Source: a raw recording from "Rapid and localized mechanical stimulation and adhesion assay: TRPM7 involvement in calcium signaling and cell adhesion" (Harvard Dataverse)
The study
The authors vibrate the gel beside human umbilical vein endothelial cells (HUVECs) with a glass probe and image calcium. One series varies gel coating, to vary adhesion; another compares siRNA against the ion channel TRPM7 with non-targeting siRNA.

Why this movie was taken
It is one of many single-field recordings made to compare conditions, here the full-coating control: 20 kPa polyacrylamide, Sulfo-SANPAH-activated and fibronectin-coated, no siRNA, 37 °C. Left: DIC. Right: same field, YPet/ECFP ratio of the Cameleon calcium sensor (higher = more calcium), log colour scale: blue ≤1.5, cyan 2.0, green 2.7, yellow 3.7, red ≥5. Brightness follows sensor fluorescence; colour in dim areas is unreliable. 40x widefield, about 0.4 µm per pixel (inferred). There are 23 unevenly spaced frames over 417 s: frames 1-5 every 30 s (0-120 s), frame 6 at 216 s, then 5-10 s steps to 357 s, then 387 and 417 s. The stimulus (about 207 Hz, brief, probe about 6 µm from the cell edge) falls in the unfilmed gap between frames 5 and 6; its exact time and the probe position are not recorded. Fluorescence was smoothed and background-subtracted, without bleach or drift correction.

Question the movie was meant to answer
Does the calcium ratio differ before and after the stimulus, and if so where and for how long?

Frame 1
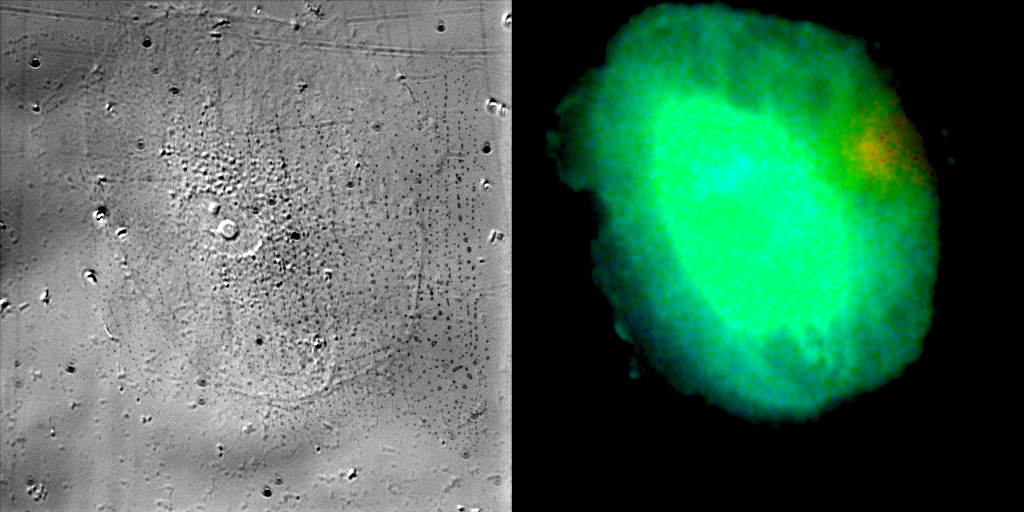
This endothelial cell grips a fibronectin-coated gel through integrins, which couple the matrix to its actin cytoskeleton, so vibration of the gel can pull on the cell through its adhesions. In resting endothelium generally, pumps in the ER and plasma membrane hold cytosolic calcium near 100 nM. Mechanical force can raise it by opening membrane channels, TRPM7 being the candidate in this study, or by triggering release from the ER. Cameleon reports such a rise because calcium-bound calmodulin folds onto its partner peptide, increasing FRET from ECFP to YPet. The experiment asks whether a brief vibration does this in a fully adherent cell, and where.

No stimulus has been given yet, and the cell is broadly spread, with vesicles and granules crowded into its central body and a thin surrounding lamella. The sensor is brightest in that body, probably because the cell is thickest there, so brightness is not calcium. The ratio there is fairly even, about 2.0–2.5, consistent with rest, although without calibration it gives no concentration. One lateral margin already reads near 4, and parts of the opposite margin read lower. These could be real local calcium differences, but the thin edge is dim and sensitive to background subtraction. The remaining baseline frames will show whether that patch persists.

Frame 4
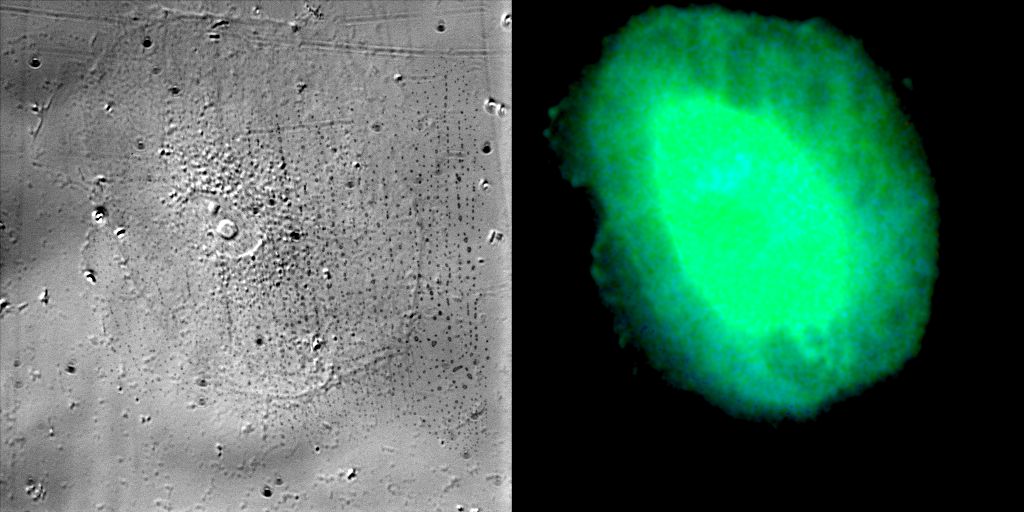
The cell has probably just ended a spontaneous local calcium event, before any vibration. This is frame 4, 90 s in. The high patch at the lateral margin fell from about 3.5, near 4 at its core, to about 2.6 within one 30 s step, then settled to about 2.4-2.5, slightly above the cell body, as it stayed afterwards. A fixed background error at the thin edge should have persisted, so the loss favours real calcium, although a one-off artefact in that first frame remains possible. Another full-coating control cell in this series also showed a brief local rise before its stimulus.

Its start was not filmed, so neither its source nor its direction is known. It could be ER release through IP3 receptors or entry through membrane channels. Its core, about 20 µm across, is larger than the puffs from single release sites known in other cells. Plasma-membrane and ER pumps probably cleared it. The central body stayed near its earlier ratio. The cell is quietly remodelling meanwhile: a curved ridge inside the margin of one end has crept about 2-3 µm inward over 90 s. Its baseline is therefore not silent, and a single local rise after the stimulus would not by itself prove a mechanical response.

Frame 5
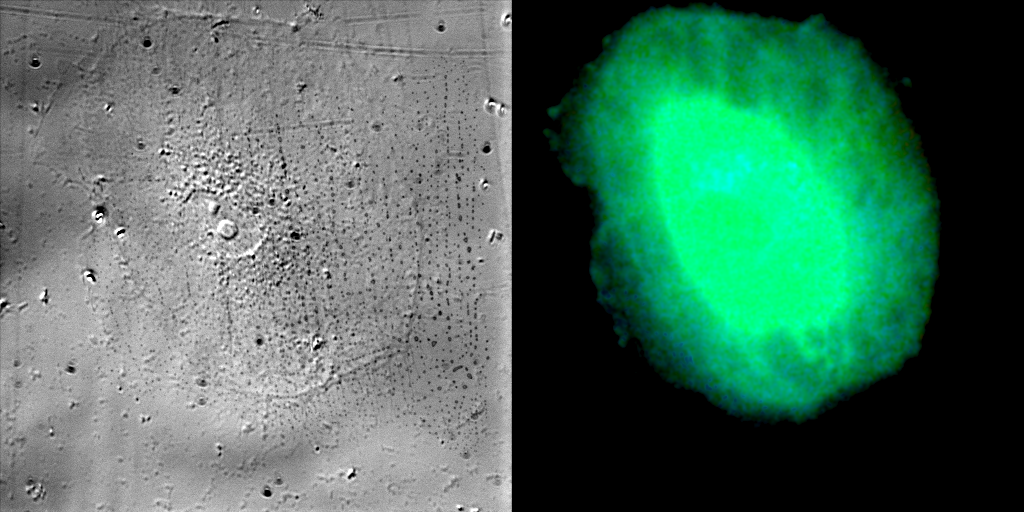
The cell is holding its resting calcium. This is frame 5, 120 s in and the last view before the vibration. The central body stays near 2.2-2.4, the lamella shows only small, patchy differences at its dim edge, and the lateral patch has not returned. At rest, leak into the cytosol is presumably balanced by the ER and plasma-membrane pumps, although frames 30 s apart could miss a brief transient.

One area of the body again reads slightly lower, near 2.2, in the same place as before. It overlies the vesicle-crowded cytoplasm beside the nucleus, while the nuclear region reads a little higher. Such a fixed pattern probably reflects organelles, through autofluorescence in the ECFP channel or acid-quenched YPet, rather than a calcium signal. The vesicle layout is essentially unchanged, but the curved ridge inside one end has continued to creep inward, by roughly 2-3 µm since 0 s. The margin there is already ruffling or retracting without any stimulus, so later movement of this ridge cannot by itself be credited to vibration.

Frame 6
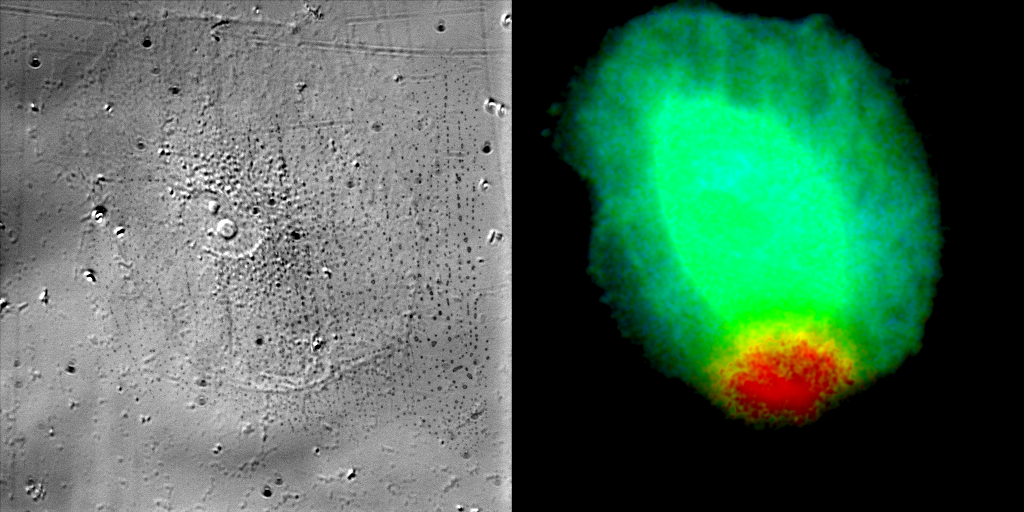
The cell now holds a strong, confined calcium rise at one end. This is frame 6, 216 s, the first view after the vibration. The ratio there has gone from about 2.3 to at least 5, the top of the scale, and falls steeply toward the nucleus, while the rest of the body and lamella stay near baseline. The rise is stronger than the early lateral patch and lies elsewhere. Three other full-coating control cells in this series also show a rise in their first frame after the stimulus. A response to the vibration is therefore likely, although a spontaneous event in the unfilmed gap is not excluded.

Calcium is probably entering through channels near the stimulated edge, perhaps TRPM7, with buffers and pumps limiting its spread. Local ER release or membrane damage could also raise it. One frame cannot show whether the zone is growing or shrinking.

The curved ridge inside this end lies a few micrometres farther inward, roughly where its earlier creep could have carried it. A second, inner fold parallel to it now stands out, probably membrane ruffling or actomyosin contraction. Whether calcium drove that fold or the probe deformed the cell is unclear.

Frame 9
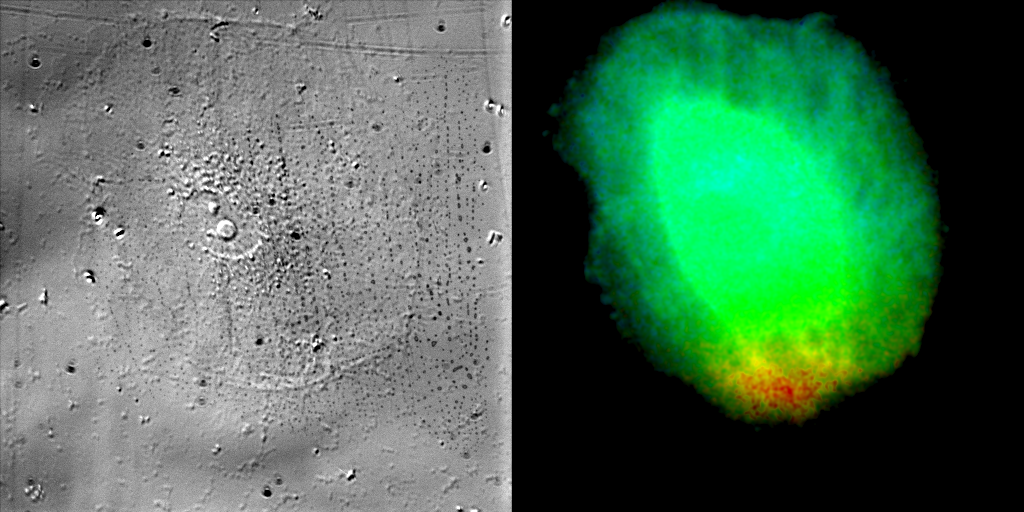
The calcium rise has spread, stalled and begun to clear without sweeping the cell. This is frame 9, 237 s. The zone was still growing after 216 s, so the response had probably begun only shortly before. Its front advanced about 8-14 µm toward the nucleus in one 5 s step, then nearly stopped. In the next 6 s the hottest core was already shrinking while the flanks still widened, most clearly into one lateral lamella, which rose from 2.4 to about 3.4. By 237 s the ratio had fallen sharply across the zone, leaving about 3 inward and above 4 near the edge. The nuclear region rose only from about 2.35 to 2.45, and the far end stayed at baseline.

A core that falls while its flanks still fill fits buffered diffusion from a source already weakening, better than a self-propagating ER wave, although local ER release could contribute. In similar HUVEC experiments, depleting the ER or blocking phospholipase C left mostly local responses, while removing external calcium abolished the response in most cells [PMC3203865]. Entry has probably fallen enough for pumps, and dilution into the cytoplasm, to lower calcium. That argues against a large lasting membrane tear, though not against a small leak or a quickly resealed one. The ridges change little over these 20 s.

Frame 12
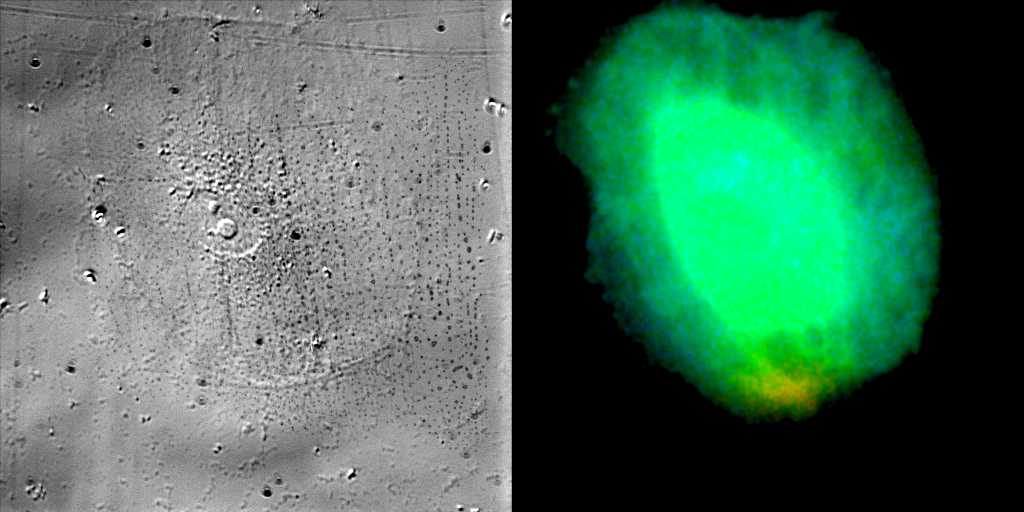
The cell is clearing most of its calcium rise, while a focus persists at the margin where calcium was highest. This is frame 12, 267 s. The body beside the zone and the adjoining lateral lamella fell to near baseline over two 10 s steps. The zone shrank toward the edge, and its core eased more slowly, from about 4.3 to 3.6, with each step smaller than the fast fall before it.

Fast and then slow decay suggests that the main influx has fallen, so pumps and diffusion restored the periphery first. The remaining focus is probably fed by weak continued entry, since diffusion should otherwise flatten it within tens of seconds; slow local clearance or ER release is also possible, and a small slow leak is not excluded. The edge is dim, so its exact ratio is uncertain.

The far end stays near baseline. The inner fold that stood out after the vibration has largely faded as calcium fell, while the older outer ridge remains and continues to creep inward. The fading fold may therefore have depended on high calcium, or been a passive deformation that relaxed.

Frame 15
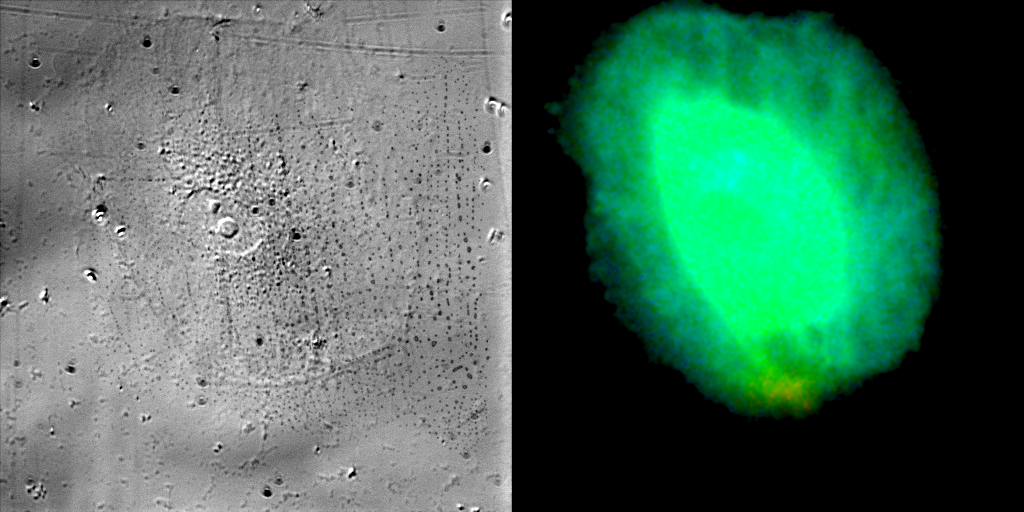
The cell is still clearing calcium slowly at the stimulated margin, with a small but persistent imbalance between supply and removal. This is frame 15, 297 s. Over these 30 s the focus shrank gradually and its core eased from about 3.6 to 3.2, with no rebound or renewed spread.

Buffered diffusion should largely flatten a zone this size, about 20 µm deep, within a few tens of seconds, so its persistence strengthens the case for weak, declining entry at the edge. Channels closing gradually would look like this. A membrane leak is a poorer fit, since laser-wounded HUVECs reseal within about 30 s [PMC10161044] and this focus has been visible for about 80 s, although a probe-induced leak could behave differently. Locally slow pumping or continued ER release is not excluded. The body next to it is near baseline, suggesting that pumps there handle whatever calcium escapes.

The far lamella shows only faint, patchy ratio differences at its dim edge, not a second response. The outer ridge persists but its inward creep is coming to a halt. The outermost few micrometres of the stimulated margin have also lost sensor fluorescence, by roughly 10-20% from the resting level, while the lamella just inside has not, so the edge is probably thinning or retracting.

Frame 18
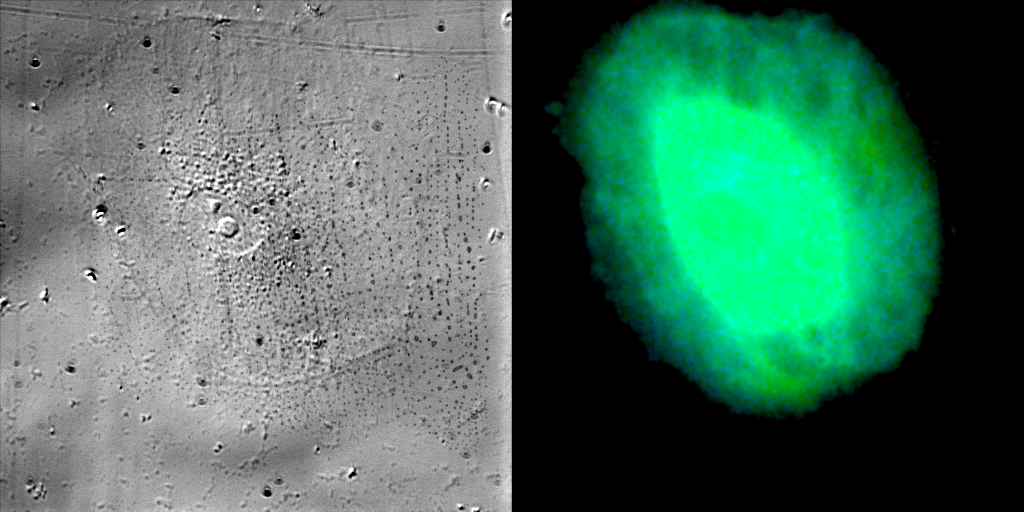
The cell has nearly ended its response at the stimulated margin, after a brief renewed supply of calcium. The focus first broadened along the edge and the adjoining tip of the body rose slightly, from about 2.5 to 2.6. Over the next two steps the core fell from about 3.3 to 2.5, only a little above baseline. This is frame 18, 327 s, so the rise has been visible for about 110 s.

The small rebound suggests a fluctuating source rather than a smoothly declining one: channels reopening, or a pulse of ER release. The signal in the brighter body tip makes edge noise alone less likely. The fall means that removal now exceeds supply, arguing against a lasting leak, though a resealed one remains possible.

Most of the body stays near baseline. The lateral margin that was high at 0 s reads about 2.5, barely above its usual 2.4-2.5 and too little to call a second event. The outer ridge persists and is now almost stationary, so keeping it does not require high calcium.

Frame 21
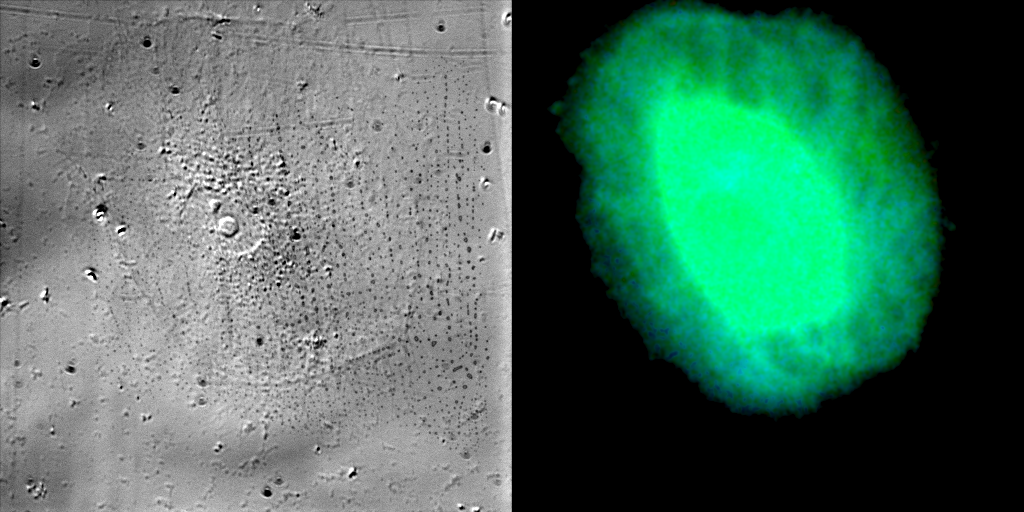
The cell has cleared the last calcium from the stimulated margin, probably because its supply stopped. This is frame 21, 357 s. The focus first brightened slightly once more, from about 2.5 to 2.7. In the next 10 s step it fell to about 2.2, level with the neighbouring lamella, and stayed there.

That quick loss suggests that local clearance, by pumps and diffusion, is fast. The long tail was therefore more likely sustained by continued, possibly intermittent, supply than by slow pumping. Channel entry or small ER releases could both do this. Return to baseline argues further against a lasting leak. The visible response spans at least about 120 s; its onset remains unfilmed.

The lateral margin that was high at 0 s rose faintly to about 2.6 at 337 s and then faded; the change is small but spans a 20 µm patch. The nuclear region did not change. The outer ridge stays where its creep ended, so this structural change outlasts the calcium signal. The outermost edge of the stimulated end remains dimmer in sensor than before the vibration, without a calcium difference.

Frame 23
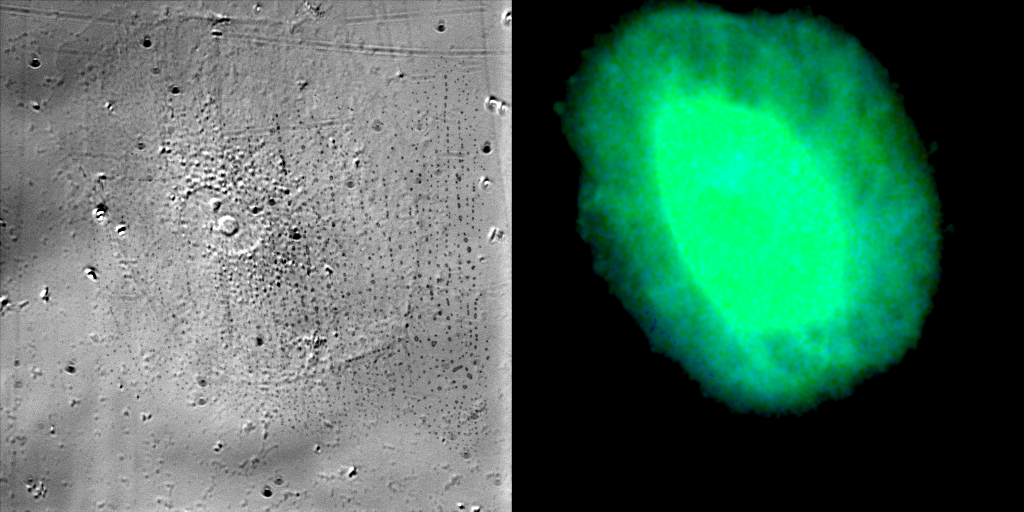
The cell has stayed at rest since clearing the signal, with calcium supply and removal back in balance at the stimulated end. These are frames 22 and 23, 387 and 417 s. In both, the ratio there remains about 2.3, with only patchy differences at the dim edge, and the body and far end also match their baseline. No rebound appears, although 30 s steps could miss a short one. The outermost few micrometres of the stimulated margin are 20-35% dimmer in sensor than before the vibration, and the fluorescent edge lies about 2 µm farther in, while the lamella just inside has kept its fluorescence. That pattern fits a thinned or retracted edge rather than sensor escaping through a lasting leak; an early, resealed tear is not excluded.

For the question asked, the ratio differed at one end only, from about 2.3 to at least 5, and the rise was visible for about two minutes. Vibration probably caused it, but this cell's early spontaneous event and the unfilmed onset prevent certainty. TRPM7 entry remains a candidate that this control alone cannot test. The outer ridge has not moved back a minute after calcium normalised, but it was already creeping inward before the vibration, so this remodelling need not be a response.

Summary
This HUVEC keeps its resting calcium low through pumps, presumably balancing leak, and grips the gel through integrin adhesions through which vibration could strain its membrane and cortex. Times follow the recording schedule. At 0 s one lateral margin read about 3.5, then settled within 30-60 s, probably a spontaneous local event. At 120 s the cell was near 2.2-2.5 throughout most of its area. A ridge inside one end was meanwhile creeping inward.

At 216 s, after the unfilmed vibration, that end read at least 5. The front advanced about 8-14 µm toward the nucleus in 5 s and stalled. The core was shrinking by 227 s while the flanks still filled, and the whole zone was clearing by 237 s. The nuclear region rose only slightly and the far end did not respond, which fits limited entry with buffering and pumping better than a cell-wide ER wave. By 267 s a focus near 3.6 remained at the margin. It faded unevenly, with small rebounds at 307 and 337 s, and reached baseline by 347 s. It stayed there through 417 s.

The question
The movie answers this partly. Where and how long are fairly clear: compared with frame 5, frame 6 shows a rise at one end, from about 2.3 to at least 5. The third of the cell at that end rose to about 3.7 on average, the middle third by about 6%, and the far third not at all. The rise is visible from frame 6 to frame 19, 216-337 s, and frames 20-23 are back at baseline. The peak exceeds or reaches the top of the scale. In a similar assay with HUVECs on fibronectin gels, 80% of control cells responded globally and 20% locally [PMC3203865]; this cell belongs with the local responders. Of three other full-coating controls examined here, one responded across the cell and two only in part of it.

The cause is less certain. The vibration and onset fall between frames 5 and 6, the probe position is unrecorded, and frame 1 shows that this cell can produce local rises unprompted, as did one other control. A response to vibration is still likely, since this rise was stronger and elsewhere, and all three other controls also rose in their first frame after the stimulus. One control cell cannot test the roles of TRPM7 or adhesion.

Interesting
1. The lateral margin that was high at 0 s rose faintly again, to about 2.6 from 2.4-2.5, near 327-337 s. It may be a recurrent site of entry or ER release. Confidence is low for so small a change at this dim edge. Long unstimulated recordings, with and without external calcium or IP3-receptor block, would test it.

2. The stimulated focus outlasted the main rise by more than a minute, flickered, then cleared within one step. This suggests continuing, intermittent supply rather than slow pumping. It also outlasts the roughly 30 s in which laser-wounded HUVECs reseal [PMC10161044], which makes a tear a less likely source. Confidence is moderate. Removing external calcium during the tail, or depleting the ER beforehand, would separate the sources; a membrane-impermeant dye would test for a tear.

3. The stimulated end changed in three ways. An inner fold seen at 216 s had largely faded by 267 s, as calcium fell. The outer ridge crept inward from 0 s, before any vibration, by about 5-8 µm in all, and stopped near 300 s, so its movement need not be a response. The outermost edge lost 20-35% of its sensor fluorescence only after the vibration, which suggests thinning or retraction. Confidence is moderate for the changes, low for their causes. Actin and adhesion imaging, with myosin inhibition or calcium chelation, would help.

